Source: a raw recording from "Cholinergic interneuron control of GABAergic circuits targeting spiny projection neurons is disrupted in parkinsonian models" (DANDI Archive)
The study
The authors ask how striatal cholinergic interneurons, which release acetylcholine, act through GABAergic interneurons on spiny projection neurons, and compare healthy mice with Parkinson's disease models. In this part, electrically evoked acetylcholine release was imaged in 280 µm sagittal brain slices.

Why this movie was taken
It is one of many repeated trials from control and Parkinson's-model mice, collected to compare evoked acetylcholine signals. This one is from a male C57BL/6 Parkinson's-model mouse (keyword: dopamine depletion), mouse 2, slice 2, field 3, trial 3; the session name lists the treatment as none. Two-photon imaging (920 nm) shows GRAB-ACh3.0, a membrane sensor that brightens on binding extracellular acetylcholine. Left: fluorescence. Right: dF/F against the 3 s before the pulse, black -20%, white +150%. The field is a disc 50 µm across; black corners and central dot are unscanned. The clip runs 0 to 10.53 s, 206 frames about 51 ms apart. One electrical pulse is logged at 4.95 s, from a bipolar electrode outside the field. Frames are smoothed over three frames and in space, so onset timing is slightly blurred; flicker is photon noise. Motion and bleaching are uncorrected. No cells are labelled.

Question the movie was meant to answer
Does sensor fluorescence change around the single pulse, and if so when, where, by how much and for how long?

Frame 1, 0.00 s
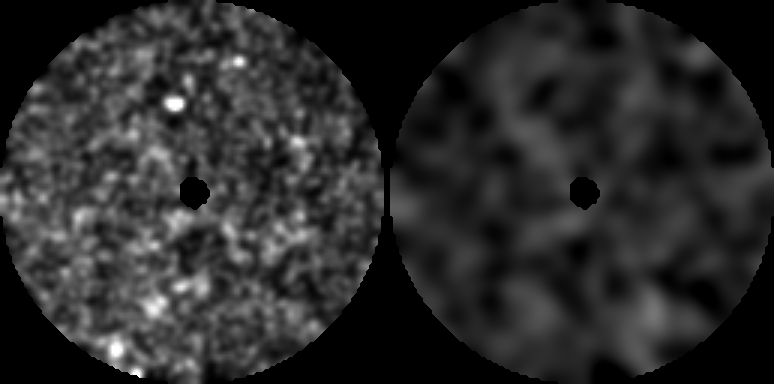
The field is a patch of striatal neuropil at rest, about five seconds before the pulse. Cholinergic interneurons are only one or two percent of striatal neurons, but their axons carry release sites every few micrometres [PMC9142149], so almost any 50 µm disc should contain many. These cells are pacemakers that commonly keep firing in slices, and acetylcholinesterase quickly breaks down what they release. The acetylcholine acts on muscarinic receptors, and on nicotinic receptors on several GABAergic interneurons, which in turn inhibit spiny projection neurons.

GRAB-ACh3.0, built on a muscarinic receptor, sits in cell membranes and reports acetylcholine outside them. Its fine, granular fluorescence fits tangled thin processes, while the few bright spots are probably sensor-rich membrane or debris, not necessarily release sites. The pulse will test how much acetylcholine local axons release, and how quickly it clears, in tissue depleted of dopamine, which normally restrains cholinergic interneurons through D2 receptors.

No release event stands out: the weak patches, including the slightly brighter one in the close-up, are within what photon noise could produce. Averaged over the field, dF/F sits about 6% above its reference, the 3 s before the pulse (about 1.95 to 4.95 s). That offset could be sensor fluorescence still settling under the laser or a slightly higher acetylcholine tone; the image alone cannot tell, and a steady tone would be invisible in dF/F.

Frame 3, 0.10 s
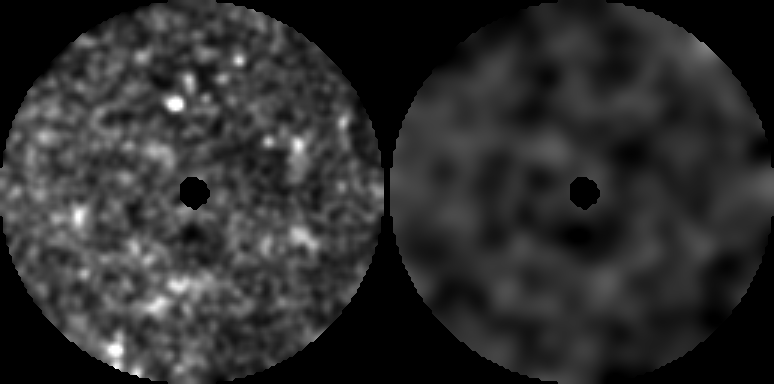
The neuropil stays at rest, with no acetylcholine release that stands out from the noise in these 0.1 s. The slightly brighter dF/F patch noted at the start has largely faded by the next frame. In brain slices, reported off-times for GRAB-ACh3.0 after electrical stimulation are about a second or longer [PMC9363114], so a real local release should have outlasted that. This strengthens the reading of photon noise. The field average edges up from about 6 to 8.5% above its reference, too small and diffuse a change to call release.

The sensor-rich spots keep their places, so they are fixed structures, and the tissue is not visibly drifting. The small area just below the unscanned centre is dim in raw fluorescence and also reads low in dF/F. It probably holds little sensor membrane, perhaps part of a cell body or a vessel, and a weak baseline makes the ratio unreliable there, so this need not mean a local fall in acetylcholine.

Spontaneous firing of cholinergic interneurons could still be going on, if each release is too small or too steady to show.

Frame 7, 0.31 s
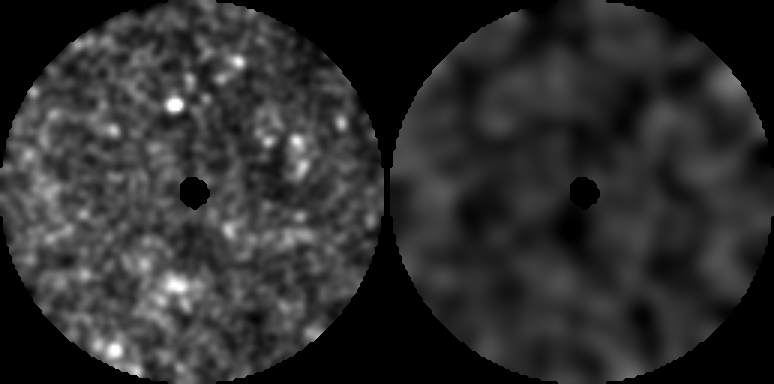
The neuropil is still at rest, with no release of acetylcholine that can be told apart from noise. The strongest candidate is a small patch of raised dF/F at the upper right rim, brightest around 0.21 s, beside a sensor-rich spot. It weakens there within about 0.1 s, and by 0.31 s the highest signal sits slightly farther along the rim. A local puff of acetylcholine would be expected to rise quickly and then fade in place as the sensor unbinds. Because smoothing over three frames stretches noise to about this duration, and the rim has fewer pixels to average, chance is the simpler explanation, though a tiny spontaneous release cannot be excluded.

The low dF/F below the unscanned centre nearly disappears by 0.21 s, then returns slightly shifted. This supports the earlier view that it reflects an unreliable, dim baseline and not a sustained fall in acetylcholine.

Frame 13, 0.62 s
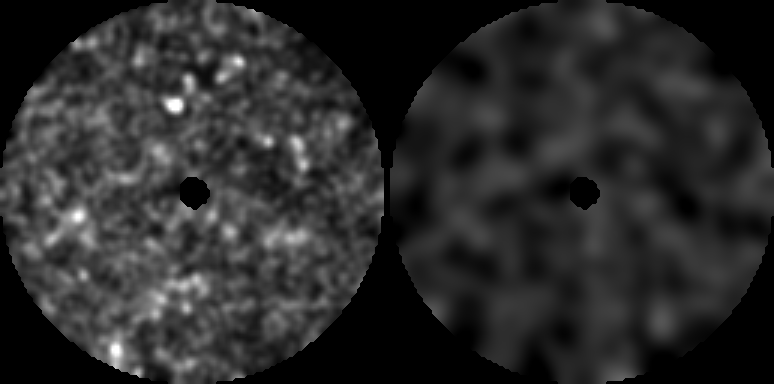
The neuropil remains at rest, with no field-wide rise in acetylcholine. Instead the field average of dF/F slips from about 8% at 0.36 s to about 5 to 6% at 0.57 to 0.62 s. A gradual fall shared by the whole field fits bleaching or settling of the sensor under the laser, though a falling acetylcholine tone would look the same.

The patch farther along the upper right rim, which was the highest signal at 0.31 s, is still raised at 0.36 s and drops sharply by 0.41 s, leaving only weak, shifting patches. It lies about 4 µm from the patch that peaked at 0.21 s, so these are two brief events in neighbouring places and not one lasting release. Each is about as long as one noisy image spread by the smoothing, and a neighbouring patch reads low at the same time, so noise at the sparsely sampled rim is likelier than spontaneous release.

The sensor-rich spots above the centre and at the lower left persist. The lower-central one and the one at the left wax and wane, but they return to the same places, so both are probably fixed sensor-bearing membrane seen through photon noise. The low reading below the centre has largely gone by 0.46 s, which further argues against a lasting local fall in acetylcholine.

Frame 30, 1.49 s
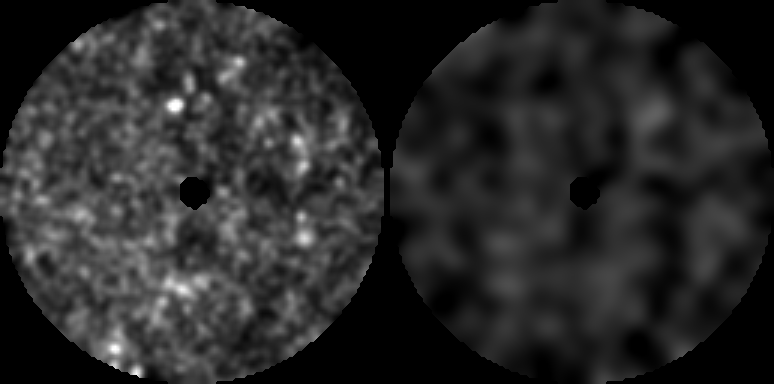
The neuropil stays at rest for another 0.9 s, with no spreading or sustained rise in acetylcholine. Cholinergic interneurons in slices typically fire a few times per second, so some axons here have probably fired in this time. If so, their single spikes release too little, or too asynchronously, to stand out from noise. A weak dF/F patch right of the centre appears at 1.18 and 1.34 s but is gone by 1.49 s, when another stands out above and to the right. Neither is convincing as release.

The left-hand spot returns to the same place several times through 1.34 s without a matching dF/F patch, as expected of a faint, fixed sensor-bearing structure.

The field average keeps sinking, from nearly 6% at 0.62 s to about 3% at 1.49 s, and the fall is slowing. A loss that is quick at first and then slower is typical of sensor fluorescence bleaching or settling once imaging starts. A slow decline in acetylcholine tone cannot be excluded, but it would have to affect the whole disc together.

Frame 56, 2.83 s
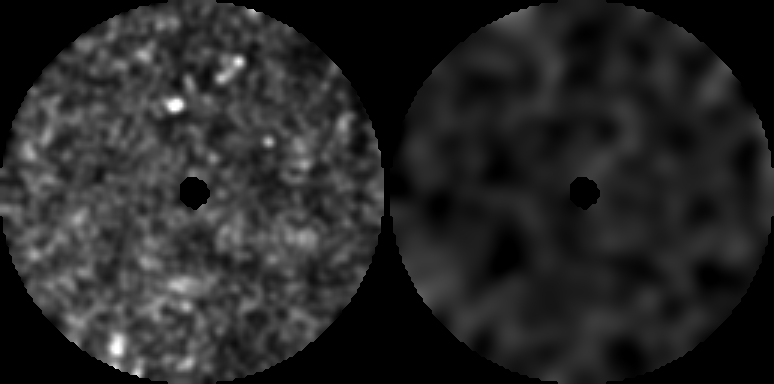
The neuropil stays at rest for another 1.3 s, with no rise in acetylcholine, either local or field-wide. The patch of raised dF/F above and right of the centre at 1.49 s is gone by 1.70 s, and later patches, at the upper left at 1.95 s and near the right rim at 2.62 s, are equally brief. If many cholinergic axons had fired together, dF/F should have risen across much of the disc. Any spontaneous firing here was therefore probably sparse or poorly synchronised, despite the loss of dopamine's restraint.

The lower-central bright structure holds its place from 1.70 to 2.36 s and faintly at 2.83 s, as fixed sensor-bearing membrane would.

From about 1.95 s the tissue is in the baseline period itself, so an average near zero is partly built in and cannot reveal a steady tone. Within it the field average still slides, from about 3% to 1%, most simply by slow bleaching.

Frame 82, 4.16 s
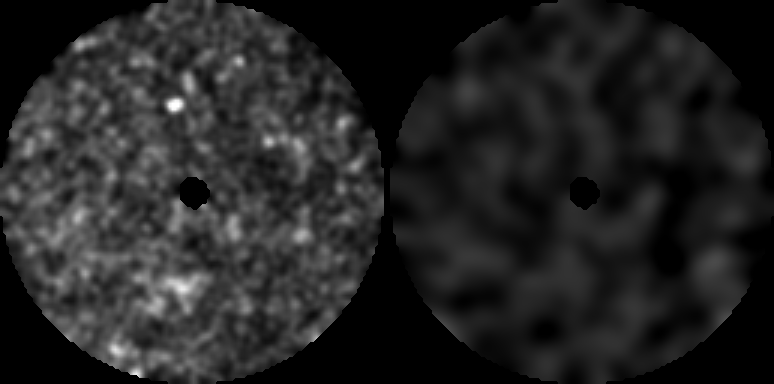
The neuropil stays at rest for another 1.3 s, with no local or field-wide rise in acetylcholine that outlasts the noise. The strongest dF/F patches, right of and above the centre at 3.70 s, last about as long as one noisy image spread by the smoothing and are gone by 3.96 s. Toward the lower right rim a weak patch stays raised from about 4.0 to 4.16 s, but no more strongly than other flicker. The cholinergic axons therefore give no sign of a large synchronous discharge.

The field average falls a further 3 points, to about 2% below its reference, so the tissue approaches the pulse on a gently declining baseline, not a flat one. Slow bleaching is the simplest cause.

Sensor-bearing membrane above the centre and at the lower centre stays in place, so the slice is not visibly drifting. Right of and above the centre, bright points repeatedly border a darker area several micrometres wide. That could be a cell body or large dendrite, with sensor on its membrane and little signal from its interior, but with no cell label this is a guess.

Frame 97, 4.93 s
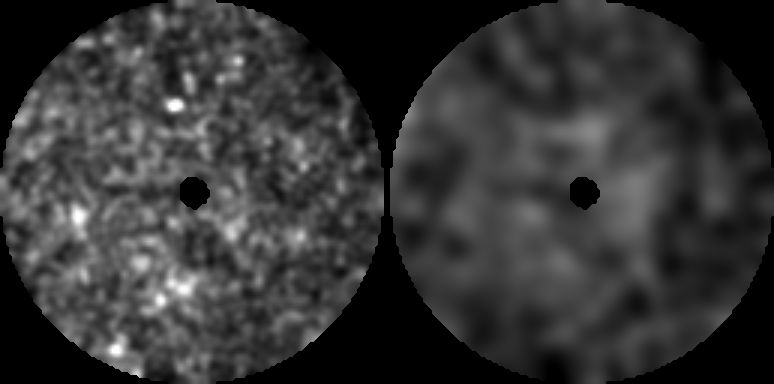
Acetylcholine is now rising across much of the neuropil, very probably released by the pulse. Until 4.83 s the tissue stayed at rest, with only short-lived patches; at 4.93 s dF/F averages about 18%, some 20 points above its level at 4.83 s, far more coherently than any earlier flicker. Each image takes about 51 ms, so the pulse logged at 4.95 s probably falls within this one, and smoothing also mixes in the next. The rise is therefore not anticipatory firing, and the true one is probably steeper.

The pulse most likely depolarised cholinergic axons directly, opening calcium channels and triggering vesicle release from many sites together. Recruitment through excited glutamatergic inputs could add to this. Such synchrony would explain why the signal emerges now when spontaneous firing did not show.

The rise is nearly 40% beside the unscanned centre, about 12% toward the rim and almost absent along the right rim. In control and other model recordings of this study the centre also responds first, whatever the tissue, so this early pattern probably reflects the order in which the disc is scanned and not where acetylcholine is released. Persistence over the next frames should separate acetylcholine binding from a brief stimulus artefact.

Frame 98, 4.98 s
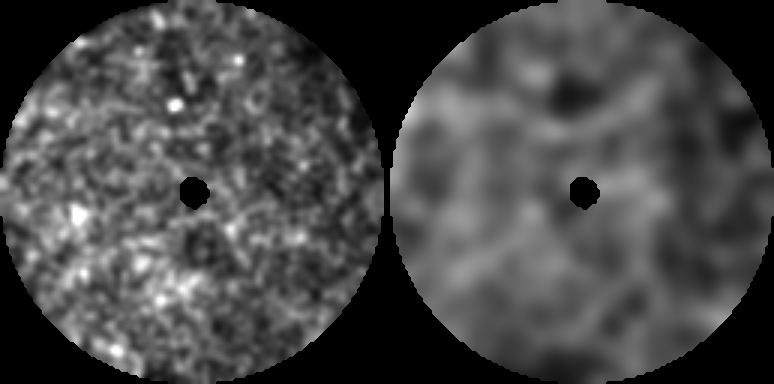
Acetylcholine is still building up around the neuropil membranes. GRAB-ACh3.0 dF/F has risen over most of the disc, from an average of about 18% to about 40%, with patches around 70 to 80%. A one-frame stimulus artefact smeared by the smoothing could also climb to this point, but it would then fall by half in the next frame, so that frame is the better test. The smoothing also makes a near-instant rise look gradual, so release itself may already be over while the sensor is still responding.

The left half, at about 47%, outstrips the right at about 34%, and the right rim lags at about 20%. Acetylcholine would probably diffuse only about 10 µm in 50 ms, even without cholinesterase, so such a broad rise needs many release sites firing nearly together, not one spreading source. The weaker right side could reflect fewer recruited axons or dimmer, noisier sensor membrane there.

The low patch above the centre is new and lies about 1 µm from a fixed bright spot; it is probably noise or poorly responsive membrane, not a local loss of acetylcholine.

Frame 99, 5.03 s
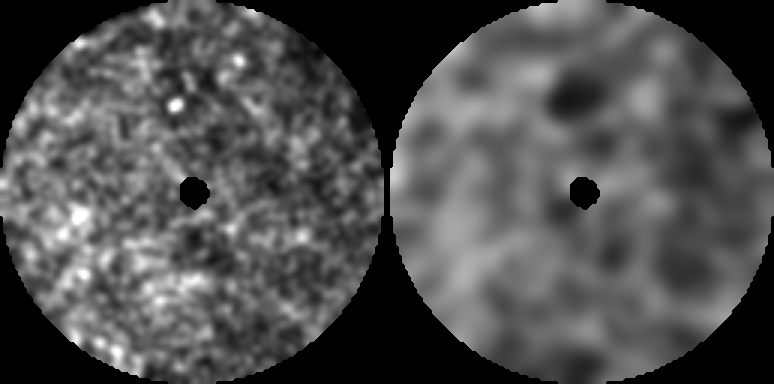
Acetylcholine binding is still increasing in the neuropil, but the climb is slowing. GRAB-ACh3.0 dF/F now averages about 48%, with patches on the left approaching 90%. A single-frame stimulus artefact would have halved by now, so this is sensor binding. The gain of 8 points, after 22 in the previous step, is as expected if a brief, synchronous release has mostly ended and the sensor is near the peak of its response, while diffusion and cholinesterase begin to remove transmitter. This is probably the first frame averaged entirely from images taken after the pulse, so little of the remaining rise should come from blending in pre-pulse baseline.

The early lead of the centre has gone: inner and outer zones now respond alike, which supports scan order as its cause. The left half still leads, at about 56% against 39% on the right, and scan order cannot explain a one-sided difference. Consecutive frames share data, so this is not yet independent evidence for uneven release.

The low patch above the centre persists and widens slightly beside the fixed bright spot, reading near zero while its surroundings reach about 45%. That makes poorly responsive or non-sensor fluorescence there somewhat likelier, though shared noise remains possible; it need not mean less acetylcholine.

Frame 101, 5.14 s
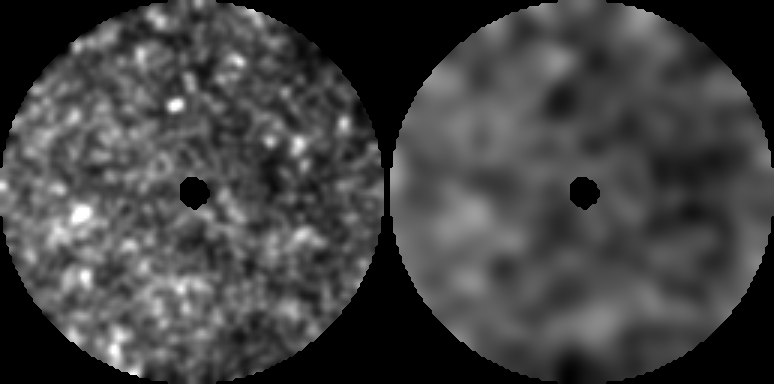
Acetylcholine's grip on the sensor is already loosening across the neuropil. GRAB-ACh3.0 dF/F slips at 5.09 s to about 41% and by 5.14 s averages about 32%, down from a peak of about 48% near 5.03 s. Because the fall is broad, the synchronous release has probably ended, and cholinesterase, helped by diffusion, is clearing transmitter faster than any continuing release replaces it. Sensor unbinding and smoothing both blur the curve, so free acetylcholine probably fell sooner and faster.

The left side remains higher, at about 39% against 26%, while parts of the right, notably the dim area right of the centre, return close to baseline. This frame shares no images with 4.98 s, so the asymmetry is now better supported, though uneven baseline fluorescence could still contribute.

About a third of the signal has gone within 0.1 s. Reported off-times for this sensor after electrical stimulation of slices are about 0.9 to 3.7 s [PMC9363114], so unbinding here is quicker than those values and clearance must be efficient.

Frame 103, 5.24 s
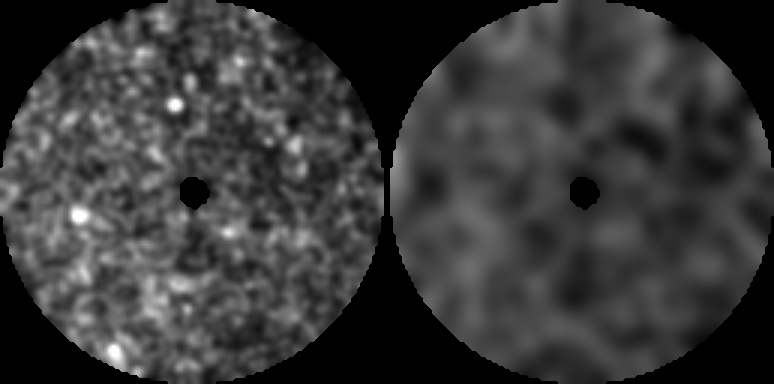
Acetylcholine continues to unbind from the sensor across the neuropil, with no sign of a second release. GRAB-ACh3.0 dF/F falls from about 32% to about 22%, so less than half the peak remains 0.2 s after it. Cholinesterase has probably removed much of the free transmitter already. In other mouse striatal slices, inhibiting the enzyme left the peak of a single-pulse GRAB-ACh3.0 signal unchanged but greatly prolonged it [PMC13449880], so clearance, and not sensor unbinding alone, helps set this tail. Nicotinic receptors on GABAergic interneurons probably see a shorter pulse than this trace suggests.

The left half reads about 26% and the right about 18%. The difference shrinks in step with the signal, the right keeping roughly 70% of the left as it did at the peak. Both sides thus clear at similar rates, and the asymmetry lies in how much was released or how strongly the sensor responds, not in removal.

The low patch above the centre has now persisted through frames sharing no images, and it sits on the fixed bright spot, not merely beside it. That spot therefore probably holds autofluorescent material or sensor that acetylcholine cannot reach, whereas the left-hand spot coincided with a strong response at 5.14 s, as expected of accessible sensor membrane.

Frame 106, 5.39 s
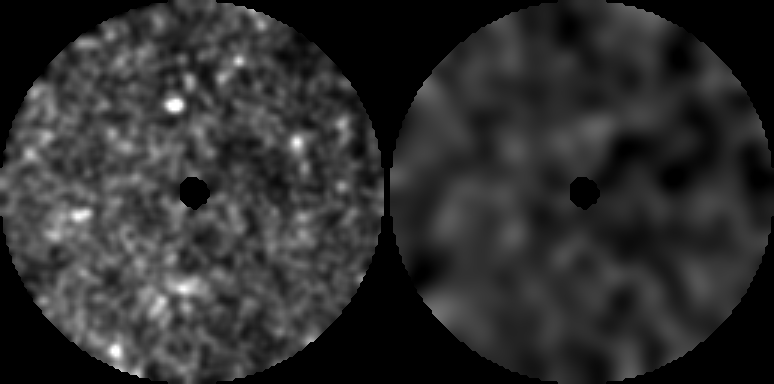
Acetylcholine signalling is nearing the end of its evoked transient: GRAB-ACh3.0 dF/F falls from about 22% to just under 10% on average, with the left half still higher, at about 12% against 6%. The loss is now slower in absolute terms, the signal roughly halving every 0.15 to 0.2 s since the peak, as expected if released transmitter is mostly gone and clearance and sensor unbinding together draw out the remainder.

A patch above the centre brightens by 5.34 s and then weakens without spreading, so it is not convincing as renewed release.

Right of and above the centre, readings drop to or below baseline. They overlap the dim area I guessed was a cell body or dendrite, where a weak baseline exaggerates noise. A pause in cholinergic firing could lower acetylcholine tone, but a field-wide undershoot would be better evidence.

The left-hand spot dims while the one above the centre stays bright, and the low patch over that spot blends in as its surroundings fall. Both fit the earlier contrast between accessible and unresponsive fluorescence.

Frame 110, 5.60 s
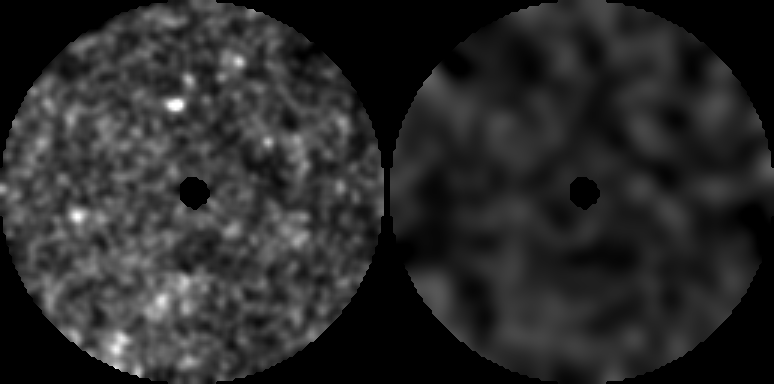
The neuropil is close to its resting acetylcholine level about 0.65 s after the pulse, but not quite back. GRAB-ACh3.0 dF/F drifts from just under 10% to about 4%. Because the slowly declining baseline stood near -2% just before the pulse, a tail of about 6 points remains, roughly an eighth of the peak and above the wobble of the field average. The field shows no second wave, so one pulse evoked one brief transient, with no sign that the cholinergic axons kept discharging together. The earlier lead of the left half has shrunk into the noise, and some of its rim now reads low.

The low readings right of and above the centre break up and shift, and part of that area is above baseline by 5.60 s. That favours noise over a local fall in acetylcholine. Cholinergic interneurons can pause after excitation, partly through dopamine acting on D2 receptors, but no field-wide undershoot is visible here; a small one could be hidden by the remaining tail.

A patch at the upper left near 5.55 s weakens within a frame, so it is not convincing release. The left-hand spot remains distinct, so much of its fluorescence is basal.

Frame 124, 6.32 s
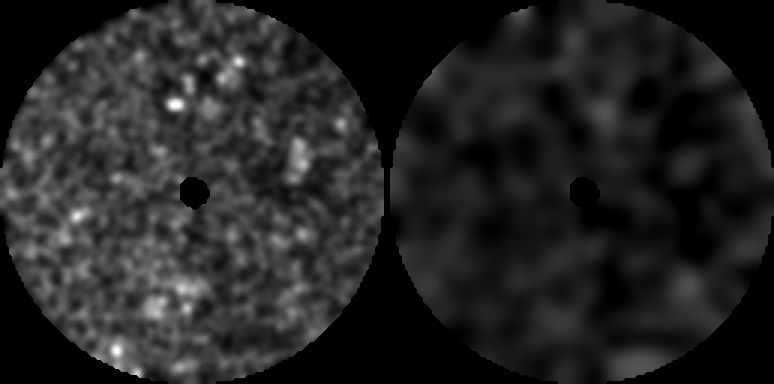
The neuropil has returned to rest, and over these 0.7 s the last of the evoked acetylcholine signal disappears into the noise. GRAB-ACh3.0 dF/F slips from about 3% to around zero by 5.86 s, stays there to about 6.27 s and reads about -3% at 6.32 s. Allowing for the baseline near -2% just before the pulse, the tail is within a couple of points of rest about 0.9 s after the pulse. By now the sensor has probably shed nearly all the acetylcholine it bound, and cholinesterase has kept transmitter from accumulating.

The slight darkening at 6.32 s brings the field only to about the level it held at 4.8 s, before the pulse, so it is not yet an undershoot. Noise or bleaching would explain it. A pause in cholinergic firing is the interesting possibility, since the sensor's tail should no longer mask one, but nothing here is large or lasting enough to claim it.

Right of the centre, the membrane bordering the suspected cell body or dendrite looks brighter at 6.22 and 6.32 s, with a weak dF/F patch nearby. Those frames share data and the patch is no stronger than other flicker, so it is not convincing release. No second field-wide wave appears.

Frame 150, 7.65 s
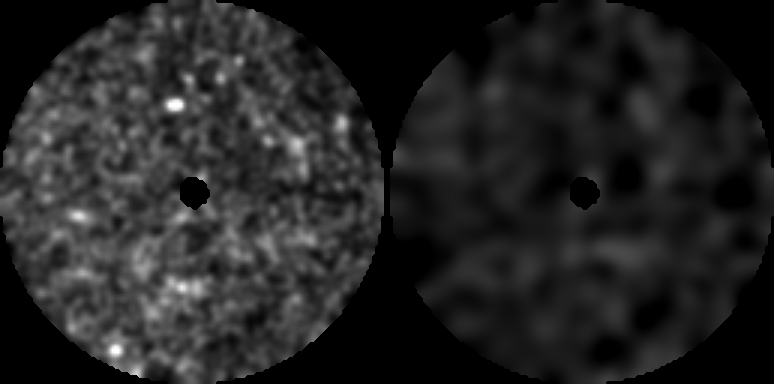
The neuropil stays at rest for another 1.3 s, with no second wave of acetylcholine and no overshoot after it. GRAB-ACh3.0 dF/F mostly lies between about -1 and -4%. The darkening seen at 6.32 s deepens slightly, to nearly -4% at 6.42 s, and eases to about -1% by 6.83 s before the field drifts down again. A brief pause in cholinergic firing would give a dip and return of this form, but the swing is only about 3 points and the field average wobbled as much just before the pulse. It also begins more than a second after release. It is therefore no support for a pause, though a small change in tone cannot be excluded.

The dF/F patch right of the centre is gone by 6.52 s, while the bright membrane there keeps its place through 7.65 s. This supports fixed sensor-bearing membrane, not local release. Later patches, such as those along the right rim and above and right of the centre, shift between frames without spreading.

The cholinergic axons thus show no detectable synchronous aftereffect of the pulse, although sparse spontaneous firing could still be hidden.

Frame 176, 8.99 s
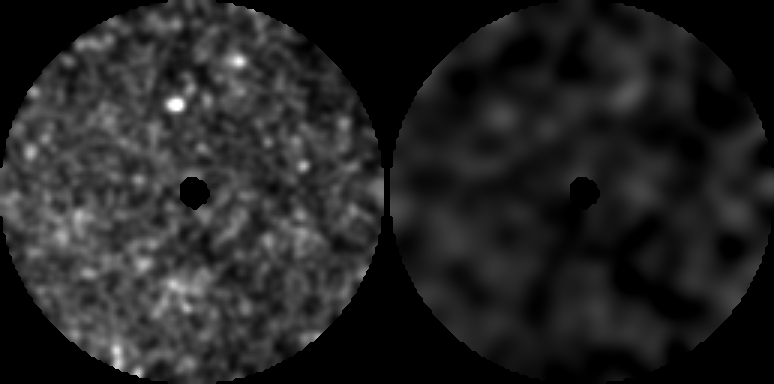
The neuropil stays at rest through 8.99 s, about 4 s after the pulse, with no second wave of acetylcholine and no dip that recovers. The GRAB-ACh3.0 field average keeps sinking slowly, from about -2.6% near 7.65 s to about -3.7% near 8.99 s. This continues the decline already under way before the pulse, so slow bleaching is the simplest cause; a gradual loss of cholinergic tone would look the same, but nothing ties it to the pulse. The cholinergic axons show no late synchronous discharge.

Above and right of the centre, weak patches stand out near 7.5 and 8.99 s, about 6 µm apart. Each lasts about as long as one noisy image spread by the smoothing, and both lie near the dim, suspected cell body or dendrite, where a low baseline exaggerates noise. Noise remains likelier than repeated local release, though sparse spontaneous release cannot be excluded.

The spot above the centre holds its place, while the one at the lower left rim looks dimmer and elongated. Noise could explain that, and dF/F shows no matching acetylcholine change.

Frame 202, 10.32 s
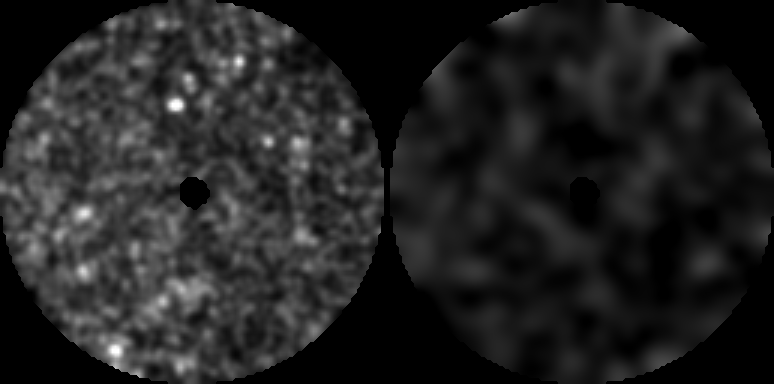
The neuropil stays at rest through 10.32 s, about 5.4 s after the pulse, with no second wave of acetylcholine. The GRAB-ACh3.0 field average slides on to about -5%, the same slow, field-wide decline as before. A patch right of the centre at 9.45 s is gone by 9.66 s. The one above and right of the centre returns at 9.86 s within about 2 µm of its place at 8.99 s, but is absent at 10.12 s; both times it lasts no longer than one smoothed noisy image, so it still shows no sustained local release. The low reading just below the centre also returns, over the dim area where the ratio is unreliable.

The lower-left rim spot brightens and dims between frames without moving, so its earlier dimming was probably noise and not a focal shift.

Over this trial, one pulse evoked a single broad transient that peaked within about 0.1 s, halved in about 0.2 s and was mostly gone by 0.65 s. Clearance therefore appears effective in this tissue, but whether dopamine depletion altered release or decay needs the control trials.

